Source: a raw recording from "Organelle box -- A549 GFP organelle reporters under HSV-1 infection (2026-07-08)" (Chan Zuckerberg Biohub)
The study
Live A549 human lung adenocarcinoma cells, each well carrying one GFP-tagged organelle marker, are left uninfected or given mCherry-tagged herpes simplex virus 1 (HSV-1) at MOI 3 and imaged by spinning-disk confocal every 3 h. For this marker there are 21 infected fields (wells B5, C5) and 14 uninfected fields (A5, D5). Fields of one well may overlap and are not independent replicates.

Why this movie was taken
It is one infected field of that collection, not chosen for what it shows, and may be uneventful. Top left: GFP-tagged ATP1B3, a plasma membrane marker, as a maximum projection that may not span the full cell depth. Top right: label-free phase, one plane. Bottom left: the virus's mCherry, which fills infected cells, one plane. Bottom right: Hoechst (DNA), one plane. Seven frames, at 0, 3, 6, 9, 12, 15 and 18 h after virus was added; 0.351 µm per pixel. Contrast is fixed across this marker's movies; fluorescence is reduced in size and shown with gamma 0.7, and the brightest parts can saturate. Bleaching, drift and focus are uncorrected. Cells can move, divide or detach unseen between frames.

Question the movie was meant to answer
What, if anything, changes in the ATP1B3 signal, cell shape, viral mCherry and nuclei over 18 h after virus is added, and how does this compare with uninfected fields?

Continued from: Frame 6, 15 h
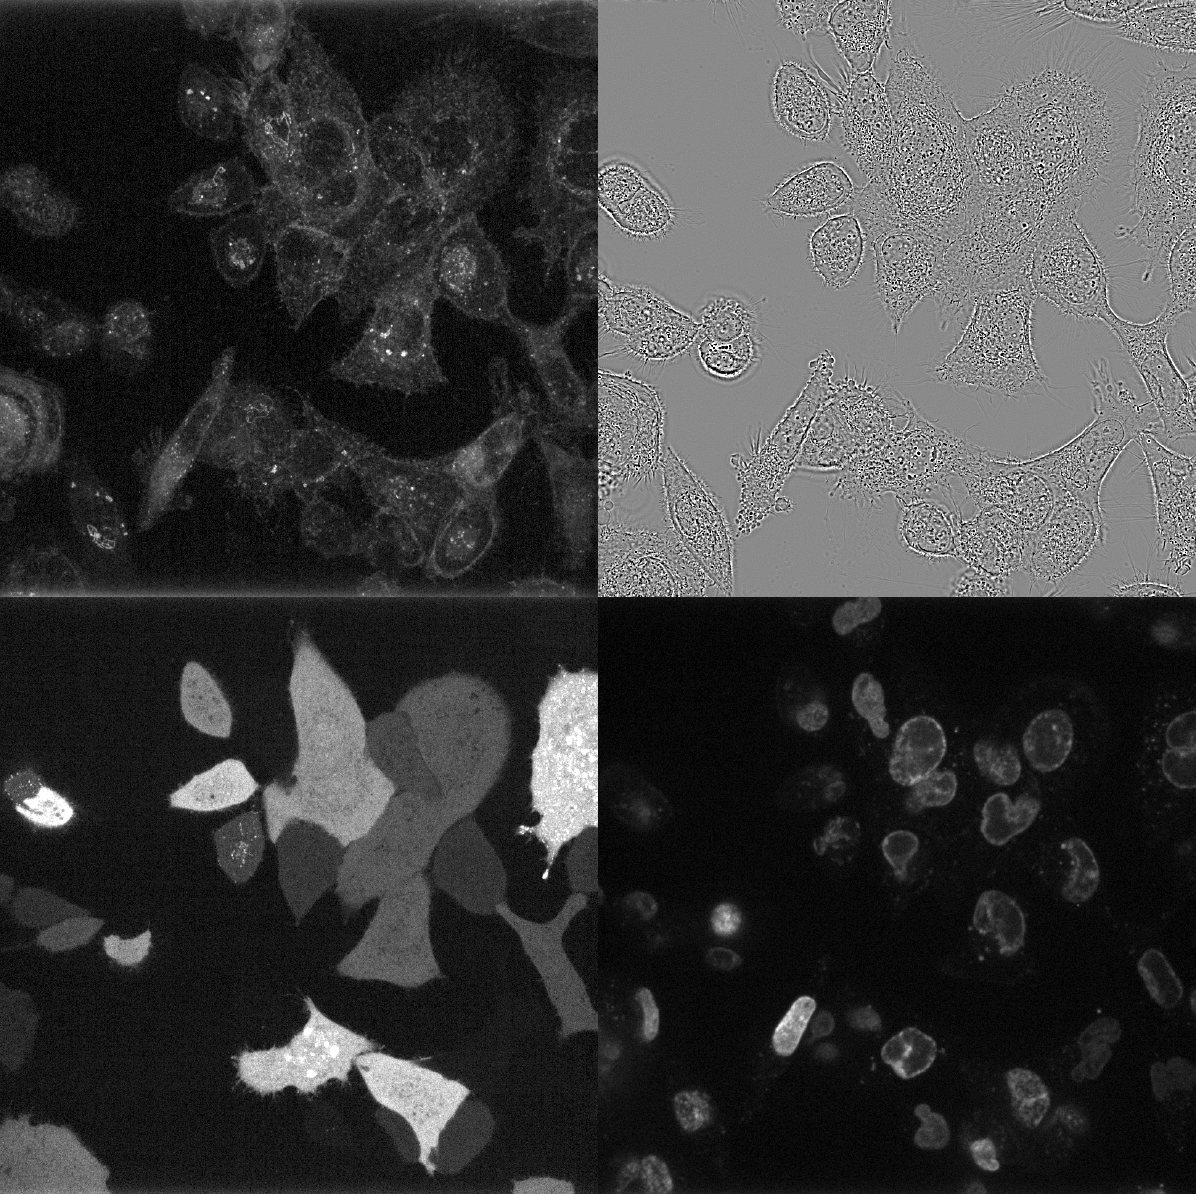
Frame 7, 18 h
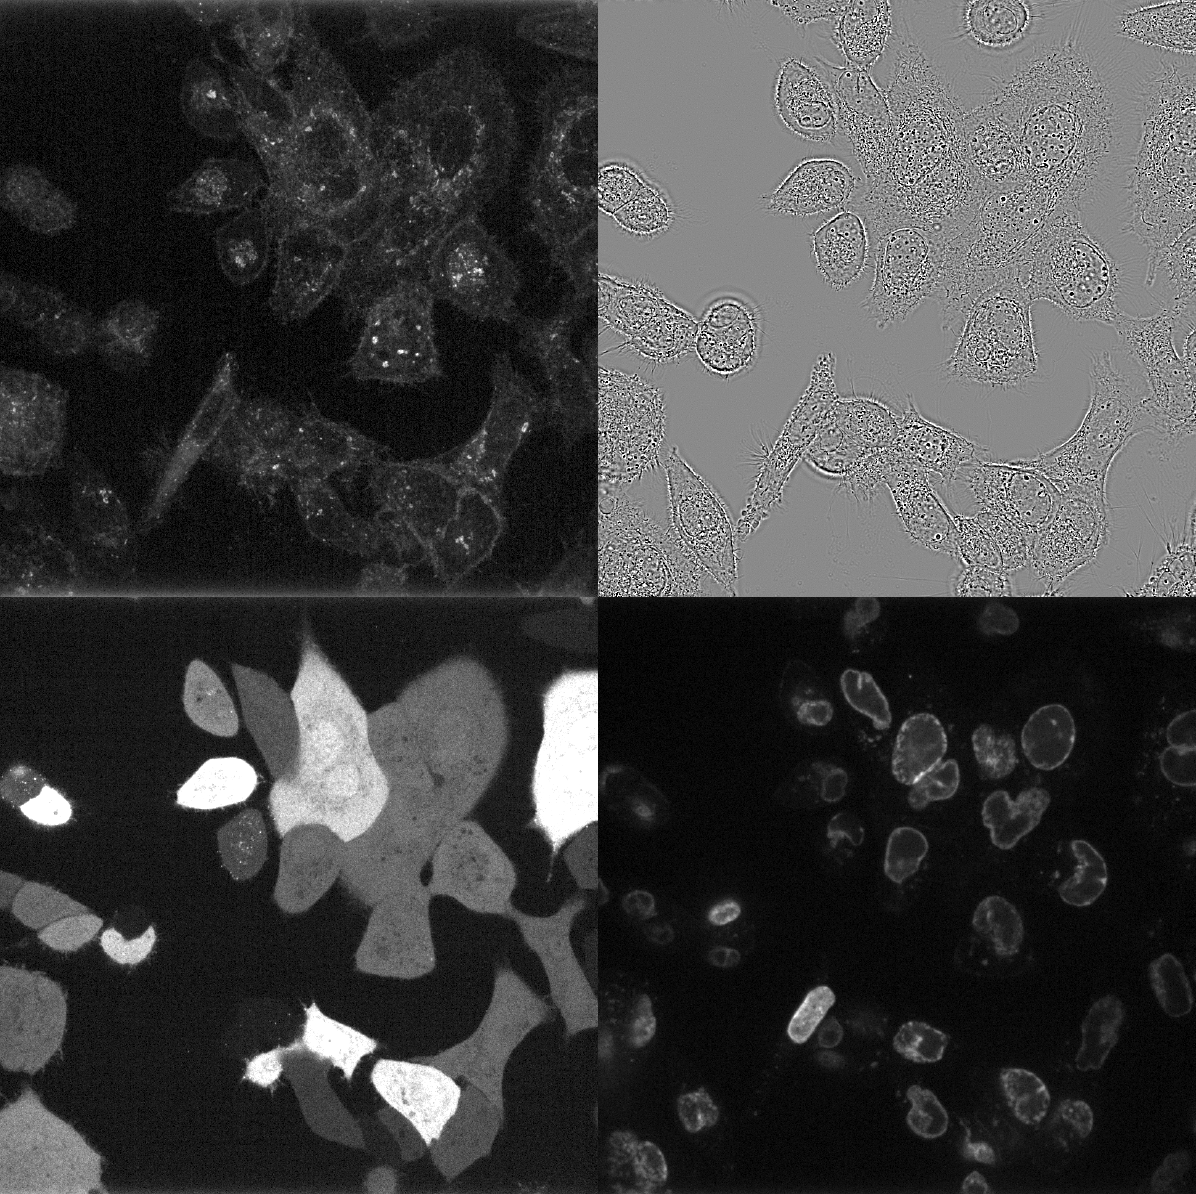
HSV-1 expression now fills most of the field. The spindle cell at the left of the upper island and several lower-island cells have become clearly mCherry-positive, while most earlier positives brighten. In one upper-island territory, mCherry is also enriched over two nuclei. To its right, a small cell that was dimmer and outlined by ATP1B3 at 15 h has lost that outline and matches its neighbours' mCherry. Fusion is possible, but still-bordered cells nearby reached the same level, so converging expression could look the same.

Cells keep retracting without mass detachment: the trapezoid cell narrows, its pointed neighbour rounds off, and the bright lower-island cell pulls into two lobes joined by a bridge. Its mCherry bodies are no longer distinct, perhaps because of saturation.

Rimmed nuclei with dim interiors predominate, yet the elongated mCherry-dark cell keeps a bright, even nucleus, strengthening the link to infection.

ATP1B3 is down to about a quarter of its starting level, against 80–90% in uninfected fields. Earlier perinuclear loops have given way to clusters, and the trapezoid cell's spots are larger. The dimming therefore far exceeds bleaching, consistent with loss and altered trafficking of the pump subunit.

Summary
A549 cells use the Na⁺/K⁺-ATPase to maintain ion gradients; ATP1B3 helps the pump reach the surface. HSV-1 is known to express its genes in the nucleus, redirecting synthesis and reshaping chromatin. At 0 h ATP1B3 lined contacts and free edges and mCherry was at background. At 3 h one member of a touching pair became faintly mCherry-positive while other cells moved or contracted; by 6 h it was about tenfold brighter and several dark cells were round, with focus above the monolayer hiding the rest. At 9 h expression appeared in more cells, some nuclei became patchy or rimmed, and ATP1B3 had already halved. From 12 to 18 h mCherry spread over most of the field at very different levels, and Hoechst rims around dim interiors became common, consistent with replication compartments displacing host chromatin (PMC5378911). ATP1B3 fell to about a quarter of its starting level, persisting in perinuclear loops, spots and clusters. Some cells retracted, but rounding was partly reversible, many positive cells stayed spread, and there was no mass detachment.

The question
Largely answered. mCherry rises from one faint cell at 3 h to most of the field at 18 h; uninfected fields stay at background. ATP1B3 over the cells falls to about 53% at 9 h, 39% at 12 h and 27% at 18 h. Two usable uninfected fields, from separate wells, keep 81–92% at 18 h, while two other infected fields, one from another well, drop to 20–24%, so bleaching explains little. The loss begins in mCherry-dark cells, before most of the reporter. Its cause is not shown: HSV-1 host shutoff removes another membrane protein, tetherin (PMC3838292), and pUL56 alters surface proteins (PMC7539533), but neither was tested on ATP1B3 here. Uninfected cells close their gaps, keep lining contacts with ATP1B3 and divide, whereas infected cells retract and expose more bare surface. Nuclear rimming is clear at 15–18 h here, while uninfected nuclei stay evenly textured apart from mitoses; lobed and bright nuclei existed at 0 h. The 6 h frame cannot be used for flat cells, and a third uninfected field, which shows no resolvable cells, could not be used.

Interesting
1. A small upper-island cell, dimmer in mCherry than its neighbours and outlined by ATP1B3 at 15 h, shares their level without that outline at 18 h. Fusion could mix their cytoplasm, but adjacent cells with clear borders reached a similar level, so converging expression is at least as plausible. Confidence in fusion is low. Photobleaching one territory and watching its neighbours would test continuity.

2. At 15–18 h an mCherry-positive cell left of the central gap forms a crescent around a dark rounded body with a bright nucleus. The two were already touching neighbours at 9 h and each keeps its own nucleus, so close apposition is the simplest reading; engulfment remains a guess. Confocal stacks with separately labelled membranes would decide.

3. The elongated dark cell keeps an even, bright nucleus and relatively continuous ATP1B3 at 18 h, yet its ATP1B3 fell by about a quarter from 12 h, more than in uninfected fields. It may be infected but slow, blocked early, or responding to its neighbours. Confidence is moderate that it lacks late changes, low on why: its nucleus was bright at 0 h, and its narrow shape concentrates projected signal. Staining for ICP4, ICP8 and viral DNA would distinguish these.

